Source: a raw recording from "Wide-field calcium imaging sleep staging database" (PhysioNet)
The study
A collection of GCaMP recordings from 12 mice, taken at 16.81 Hz and scored by the authors in 10 s epochs as wake, NREM sleep, REM sleep or artefact, made for sleep staging from wide-field calcium images.

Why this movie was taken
It is one recording of many; this minute was picked to include a change of state if there was one, not for what it shows, so it may be uneventful. The whole dorsal cortex of a live mouse is filmed in one grey panel; the front of the brain appears to be up. GCaMP reports calcium; single cells are not resolved. The authors scored the six 10 s epochs awake, awake, awake, NREM, NREM, NREM, so the scored change is at 30 s; no stimulus is mentioned. Mid-grey is baseline, white +1.5%, black -1.5%; outside the brain is black. The data are as processed by the authors, and the whole-brain mean appears to have been removed: shared slow waves are hidden and regions can look opposed. 504 frames cover 0 to 60 s (about 0.12 s apart), each the mean of 2, enlarged 4-fold. One contrast is used throughout, set for this movie alone. Scale not recorded.

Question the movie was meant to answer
How is relative calcium activity distributed over the dorsal cortex through this minute, and does its pattern, size or timing differ between epochs scored awake and NREM?

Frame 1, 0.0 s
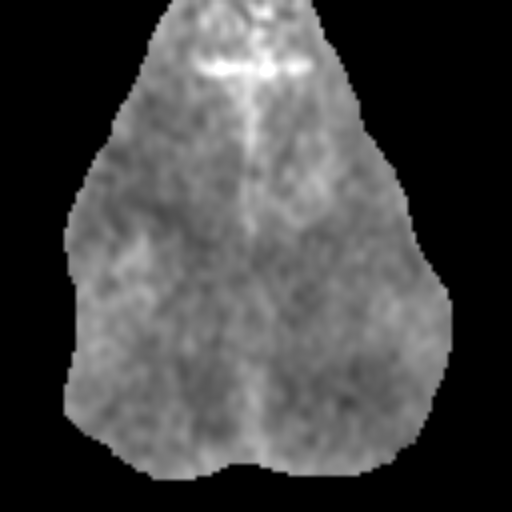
The mouse's dorsal cortex is being filmed in the epoch scored awake, and its relative activity is weak and patchy, with no single region dominating. The sheet runs from frontal and motor cortex at the front, through somatosensory cortex at the sides, to retrosplenial cortex along the rear midline and visual cortex beside it. GCaMP, probably in excitatory neurons, brightens when spiking and synaptic input raise calcium, so each point pools many cells and their processes.

In other work, wakefulness keeps cortical neurons depolarised and desynchronised through cholinergic and noradrenergic input, with local changes tied to movement and sensation. As that drive falls in NREM, populations alternate between active and silent periods, producing slow waves. The recording asks whether the relative pattern changes near 30 s; waves shared by the whole cortex would be hidden by mean removal.

Now, motor cortex on one side of the midline and lateral, probably somatosensory, cortex on the opposite side sit slightly above baseline, while posterior, probably visual, cortex is slightly below, more clearly on one side. The strongest signal follows the midline and a narrow crossbar near the olfactory bulb border, where large venous sinuses run, so blood volume or brain motion explains it better than neuronal firing. One frame cannot identify a brain state.

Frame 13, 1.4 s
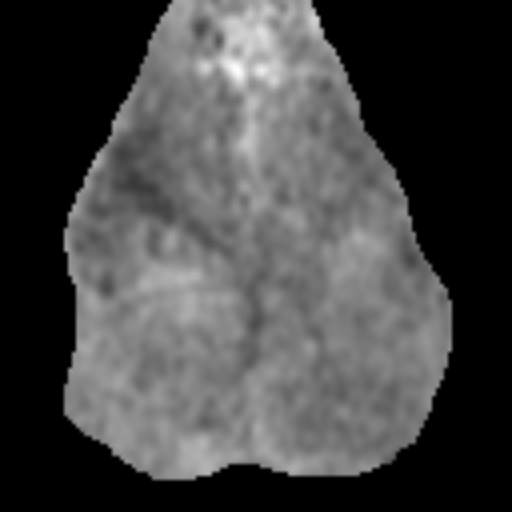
The mouse's parietal and medial somatosensory cortex, probably including hindlimb and trunk areas, goes through a brief calcium rise in both hemispheres at once. Medial posterior cortex dips near 0.5 s; two matching patches appear by 0.7 s, peak near 1.0 s, and have mostly faded by 1.4 s. Near-mirror symmetry suggests synchronous firing, through callosal links or shared thalamic or arousal input. Body movement or a drowsy, slow-wave-like burst could each produce it, and neither was recorded here.

The midline sinus swings sharply negative at the same peak and then recovers. Blood there carries no GCaMP, so subtracting a rising cortical mean would push it down: a cortex-wide rise was probably hidden, with these patches exceeding it. The earlier bright midline may therefore partly mirror low shared activity, rather than only blood volume or motion. An oblique band at one hemisphere's frontal–somatosensory border stays relatively low, so the recovery is not fully symmetric.

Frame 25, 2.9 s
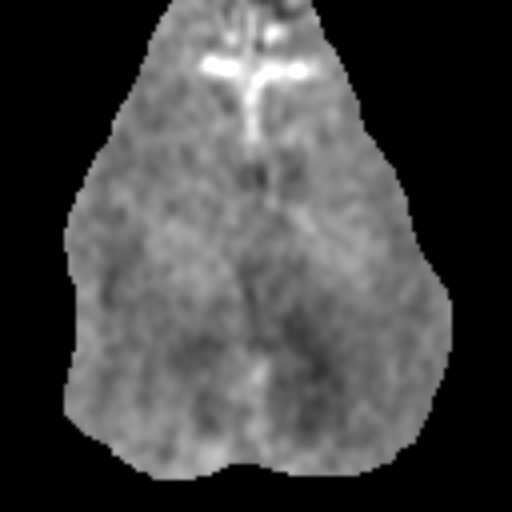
The parietal and medial somatosensory cortex rises again in both hemispheres. The patches grow by 1.7 s, peak near 1.9 s, about 0.9 s after the first burst, and then fade. Two rises do not establish a rhythm, but this spacing would suit slow, drowsy-type synchrony as well as repeated movement. Frontal and motor cortex is relatively low at the peak; it may be less active, or just rise less than the subtracted mean.

The fall is uneven: the patch outlasts its partner, to about 2.6 s, in the hemisphere with the oblique low band, so the two sides are coupled but not locked. By 2.9 s medial posterior cortex, probably visual and retrosplenial, has dipped on both sides, more deeply in the other hemisphere.

The posterior midline again goes negative, but the anterior sinus and crossbar brighten. Mean subtraction alone, as I suggested earlier, cannot explain both; local blood volume or brain motion probably contributes.

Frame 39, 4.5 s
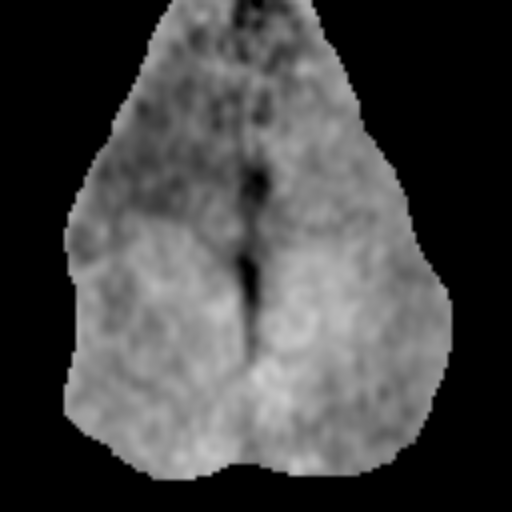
The mouse's relative activity shifts from front to back, then loses its left-right balance. From 3.1 to 3.5 s, motor and medial frontal cortex rises in both hemispheres while medial posterior, probably visual and retrosplenial, cortex stays low. By 3.6 s parietal cortex has joined in, mainly in the hemisphere opposite the oblique low band, and by 3.7 s the opposition has mostly gone. Visual cortex may have been quiet, or only risen less than the subtracted mean; the backward shift could be a travelling wave or areas firing in turn.

From 3.9 s frontal-motor cortex drops in the hemisphere with the oblique band, while opposite motor cortex is briefly high at 4.3 s. By 4.5 s this low is deepest and ends sharply at its somatosensory border, while parietal cortex is raised on both sides, more so in the other hemisphere. One-sided input or movement could cause this. The paired parietal rise comes about 2.6 s after the last, so the earlier 0.9 s spacing was not a steady rhythm.

The midline is darkest with the 4.5 s parietal rise, fitting a hidden shared increase. The crossbar is darkest earlier, at 3.8 s, so the two do not simply share one cause.

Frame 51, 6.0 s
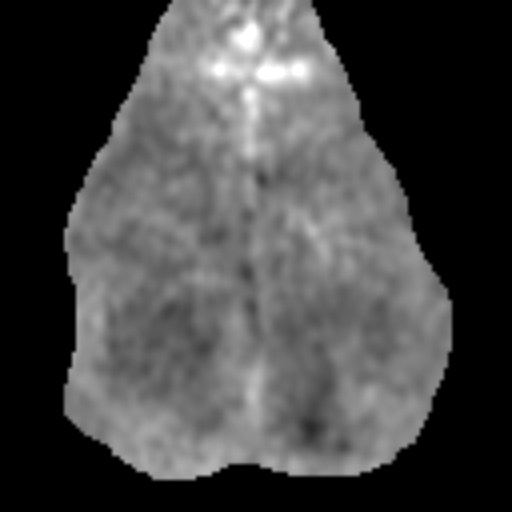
The mouse's cortex settles after its one-sided burst, and posterior cortex then goes relatively quiet on both sides. The broad parietal rise shrinks by 5.0 s to small patches in medial somatosensory cortex, and the one opposite the low frontal area outlasts its partner until about 5.2 s. That frontal-motor low, present since 3.9 s, retreats laterally and becomes faint by about 5.5 s. The imbalance thus lasted about 1.5 s, as a passing input or movement would produce, though one episode cannot exclude a lasting difference between hemispheres.

Parietal and visual cortex then dips in both hemispheres by 5.7 to 6.0 s. The deepest spot, in medial visual cortex, starts near 4.8 s in the hemisphere that dipped more at 2.9 s. Reduced firing after the burst, as in a slow-wave silent period, would fit, but so would calcium simply clearing.

The anterior sinus and crossbar brighten within 0.25 s near 4.6 s, fast for blood volume; the end of a hidden shared rise or brain motion is likelier.

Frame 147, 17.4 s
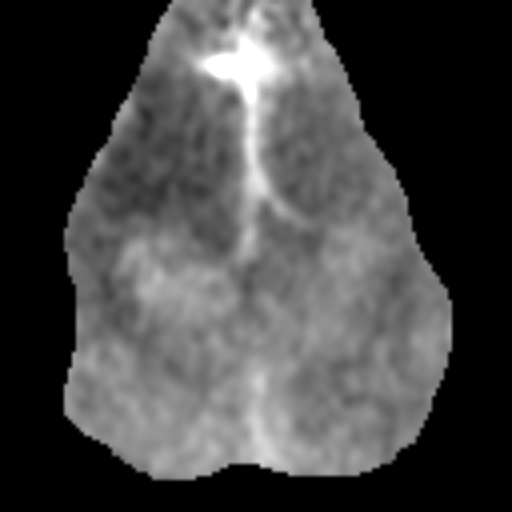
The mouse's cortex, still scored awake, gives a long, broad rise and then swings from front-dominant to back-dominant activity. From about 8.3 to 10.5 s motor and then parietal cortex is relatively high, mostly in the hemisphere opposite the oblique low band, peaking in parietal cortex on both sides near 10.3 s. The sinus and its veins are dark throughout, fitting a hidden shared calcium rise of over 2 s. Visual and parietal cortex then dips on both sides near 12.3 s as the crossbar turns bright, and frontal-motor cortex is high in both hemispheres from about 13 to 15.1 s. By 16.0 s this has reversed: medial parietal patches peak together while lateral frontal-motor cortex is low, and that low spreads medially and persists to 17.4 s as the patches weaken. Drowsy synchrony or movement could produce this, and only relative levels show.

The frontal low is again deeper in the hemisphere with the oblique low band, so the imbalance recurs on the same side.

From 16.7 s the sinus and a curved tributary vein brighten. Their vessel shape rules out local firing there; a hidden shared calcium fall or blood-volume change after the burst is likelier.

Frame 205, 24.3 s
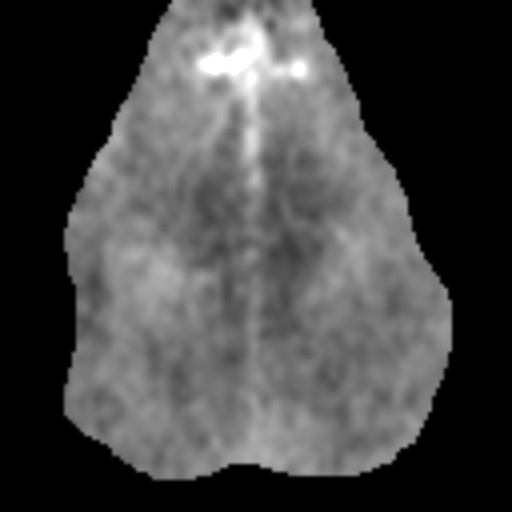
The mouse's cortex, still scored awake, swings back to front-dominant activity, keeps it in one hemisphere, then gives a lopsided parietal rise. By 18.6 s medial frontal-motor cortex is mildly high on both sides, while medial parietal and visual cortex is low. The parietal low then fades, but from about 19.3 to 22 s frontal-motor cortex stays raised in one hemisphere only, and is near or below baseline in the hemisphere with the oblique low band. Parietal and medial somatosensory cortex then rises in that same favoured hemisphere, to about 0.85% at 21.7 s against about 0.3% in its partner. Unequal local recruitment or sensory input could do this, rather than tight callosal locking. By 24.3 s medial motor and adjoining hindlimb cortex is low on both sides, a more medial pattern than at 17.4 s.

The sinus and tributary veins flip from bright at 18.6 s to darkest near 21.8 s, with the parietal peak, and back to bright by 23.3 s, fitting a hidden shared calcium fall, rise and fall. At 20.9 s, however, the anterior sinus has darkened while a midline segment just behind it stays bright, so blood volume or motion probably contributes too.

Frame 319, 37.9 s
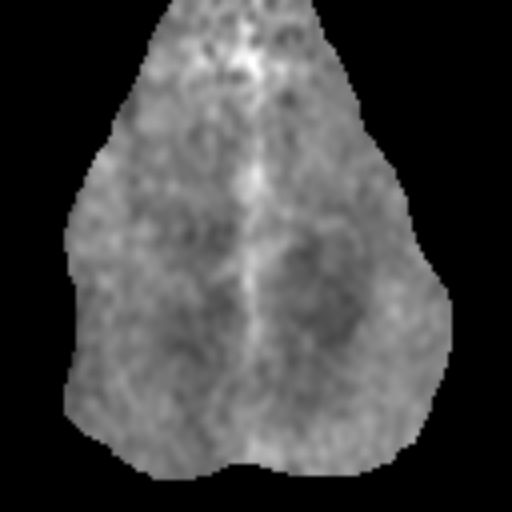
The cortex passes from the epochs scored awake into NREM without an abrupt change of pattern, still swinging between posterior lows and frontal highs. Still in wake, posterior cortex is low at 25.5 s; motor cortex and one hemisphere's parietal cortex then rise together near 27.1 s with the sinus dark, and contrast is weak from about 28 to 29.8 s. Near 30.5 s frontal-motor cortex falls on both sides as the sinus and its veins brighten; by 31.9 s the low has moved to parietal and visual cortex, deeper in the hemisphere opposite the oblique low band. This fits a hidden shared calcium fall, as in a slow-wave silent period, though blood volume could contribute. The same order, frontal then posterior low under a bright sinus, ran in wake from 16.7 to 18.6 s, so it does not mark sleep onset.

By 34.2 s frontal-motor cortex is high on both sides, more strongly in the hemisphere with the deeper low, and the anterior sinus is dark, suggesting a shared rise favouring the front. It stays raised to about 36 s. By 37.9 s the parietal low is back but milder. A midline spot stays bright while the anterior sinus darkens, so mean removal alone cannot explain it.

From 30 to 38 s, fluctuations at 1 to 2 Hz are no stronger than in wake, so faster slow waves do not yet show.

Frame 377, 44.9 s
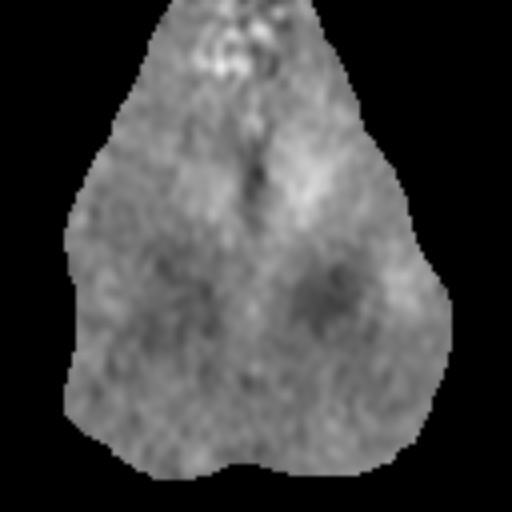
The cortex, still in epochs scored NREM, alternates between a relative parietal low and brief parietal or motor rises. Near 38.3 s the low is on both sides, and at 39.1 s it is briefly deeper opposite the side favoured at 37.9 s. By 39.8 s it gives way to a short parietal rise, mainly in the originally favoured hemisphere, with medial motor cortex raised. The low returns on both sides at 42.1 to 42.6 s, deeper in that original hemisphere, and is gone by 43.3 to 43.7 s. Paired medial motor patches then rise at 44.0 s and again at 44.6 to 44.9 s, each with parietal cortex low. Local silent periods within slow waves could do this, though parietal cortex may only be rising less than motor cortex.

The crossbar sinus is darkest with the parietal rise at 39.8 s, bright with the low at 42.6 s and dark again by 43.3 to 43.7 s, fitting a hidden shared rise and fall. At 44.9 s, however, it is bright while the midline sinus is dark, so blood or motion contributes.

Fluctuations at 1 to 2 Hz are stronger here than earlier in the minute, as faster NREM slow waves would produce, though movement could do the same.

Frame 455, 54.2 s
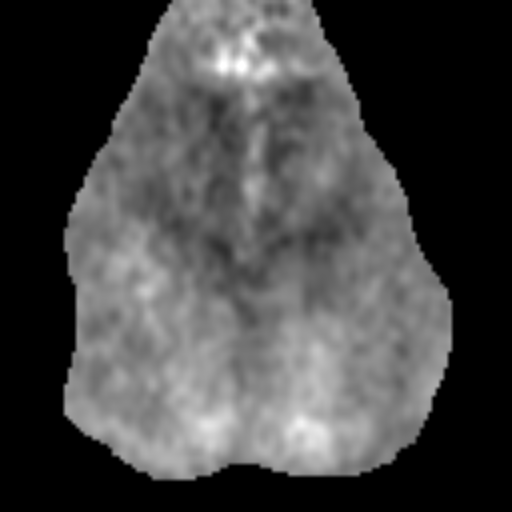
The cortex, in epochs scored NREM, fires two strong bursts separated by weak contrast. After small rises in motor and one-sided parietal cortex, a sharp parietal burst peaks at 47.0 to 47.1 s, near 1.2% in the hemisphere where the parietal lows were usually deeper and 0.6% in its partner. Frontal-motor cortex is low, more so on the partner's side, and the burst collapses within about 0.1 s. Lateral somatosensory and posterior cortex is then mildly high on both sides near 48.2 s, and contrast is weak to 51.2 s.

Visual cortex rises from 51.4 s, with a brief paired parietal pulse at 52.0 to 52.1 s and a lull at 52.5 s. The main burst follows: visual cortex peaks at 52.7 to 52.9 s and parietal and medial somatosensory cortex at 53.3 s, so it moves forward within about half a second, with frontal-motor cortex low. Forward travel suits a slow wave; in other work, visual-to-motor waves occur in mice recovering from anaesthesia [PMC5401891].

By 54.2 s the parietal peaks have collapsed, leaving small patches in rear medial visual cortex, while the frontal low extends back along the midline. The crossbar flips from dark to bright, fitting a hidden shared rise and fall: probably a slow-wave active period ending, though movement or arousal could do this.

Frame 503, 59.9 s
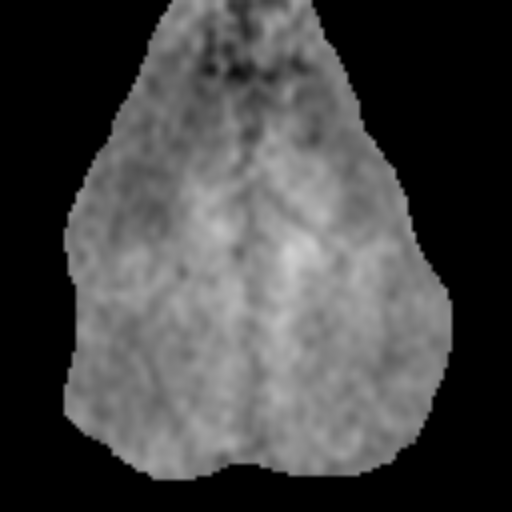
The mouse's cortex follows its NREM burst with a deep, lopsided posterior low, then settles into weaker, faster swings. From 54.5 s, for about a second, parietal and medial somatosensory cortex is strongly low in the hemisphere whose visual patch was brighter at 54.2 s, and only mildly low in its partner. The crossbar, anterior sinus and a tributary vein are bright, fitting a hidden shared calcium fall: probably a slow-wave silent period after the burst, recruited unequally. The posterior sinus brightens much less, so blood volume or motion probably adds to the signal. The same hemisphere also had the larger parietal swings in wake, so uneven optics or GCaMP expression could exaggerate the difference.

By 56.1 s the low has gone and lateral frontal-motor cortex is relatively low on both sides. Small swings then alternate within fractions of a second: paired motor patches near 56.8 s, medial parietal cortex at 57.5 s, motor cortex again at 58.0 and 59.6 s. By 59.9 s medial motor, hindlimb and parietal cortex is modestly raised, with a dark crossbar.

Over the last 20 s, fluctuations at 1 to 2 Hz carry nearly three times the power of the wake epochs, as faster NREM slow waves would produce. The slow front-back opposition is shared with wake.

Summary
The mouse's dorsal cortex works as linked regions whose calcium, reported by GCaMP, rises and falls together across the hemispheres, probably through callosal links and shared thalamic and arousal input. Only activity relative to the brain mean shows.

In epochs scored awake, parietal and medial somatosensory cortex rose in both hemispheres near 1.0, 1.9, 4.5, 10.3 and 16.2 s, and mainly in one hemisphere at 21.7 and 27.1 s. Frontal-motor cortex was high at 3.1 to 3.5 s and about 13 to 15.1 s.

At 30 s nothing switched abruptly: a frontal low at 30.5 s passed into a posterior low at 31.9 s, repeating a wake sequence from 16.7 to 18.6 s. From about 38 s, in NREM, parietal lows and motor or parietal rises alternated faster. Sharp bursts came at 47.1 s and 52.7 to 53.3 s, the second moving from visual to parietal cortex and followed by a deep, lopsided parietal low from 54.5 s.

The anterior sinus often swung opposite to the parietal rises, probably in part because subtracting a shared rise pushes it down.

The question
This movie answers it partly. Relative activity is spread mainly as front-back opposition, usually paired across hemispheres but often unequal, and this pattern is present in both states. The slow swings (below 0.8 Hz) are not clearly larger in NREM. Timing differs: fluctuations at 1 to 2 Hz carry nearly three times more power from 40 to 60 s than in wake, but not from 30 to 38 s, so the change follows the scored transition by about 8 to 10 s. Two other recordings of this mouse agree on average (about twice the power in NREM epochs over the three, with overlap). The largest parietal rises (47.1, 53.3 s) and deepest low (54.5 s) were in NREM, but they are few. The kymograph follows the anterior midline and crossbar sinus rather than cortex; its bright phase near 30 s resembles one at 17 to 19.5 s, so it does not mark sleep onset. Hidden shared waves could still differ.

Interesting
1. One hemisphere usually had the lower frontal-motor cortex (3.9 to 5.5, 16 to 17.4, 20.2, 47 s), and the other the larger parietal swings, in both states. The parietal difference recurs in two other recordings of this mouse, the frontal one clearly in only one. A fixed difference in optics, GCaMP expression or anatomy is therefore likely for parietal cortex; lateralised motor drive or posture remains possible in front. Test it with paw and whisker video and a raw fluorescence map.

2. The paired posterior burst moved forward from visual cortex (52.7 to 52.9 s) to parietal cortex (53.3 s) and gave way to a one-sided low within about 1.2 s. Active and silent periods of one travelling slow wave could do this; movement or arousal remains possible. I am fairly sure of the sequence, and unsure of the mechanism, from one example. Test it with bilateral local field potentials, EMG and data without mean removal.

3. The anterior sinus swung in both states, about 6 s apart from 6 to 38 s, though this spacing does not exceed what slow random drift could give and is absent in the two other recordings. Its troughs coincide with, or slightly precede, parietal peaks, which fits mean subtraction better than a blood response trailing the parietal firing. A midline spot just behind it jumped bright at 16.7 s and near 30.5 s for several seconds each, apart from the sinus, so blood volume or motion is mixed in. Test it by comparing the removed mean trace, haemoglobin reflectance and motion estimates with the sinus signal.

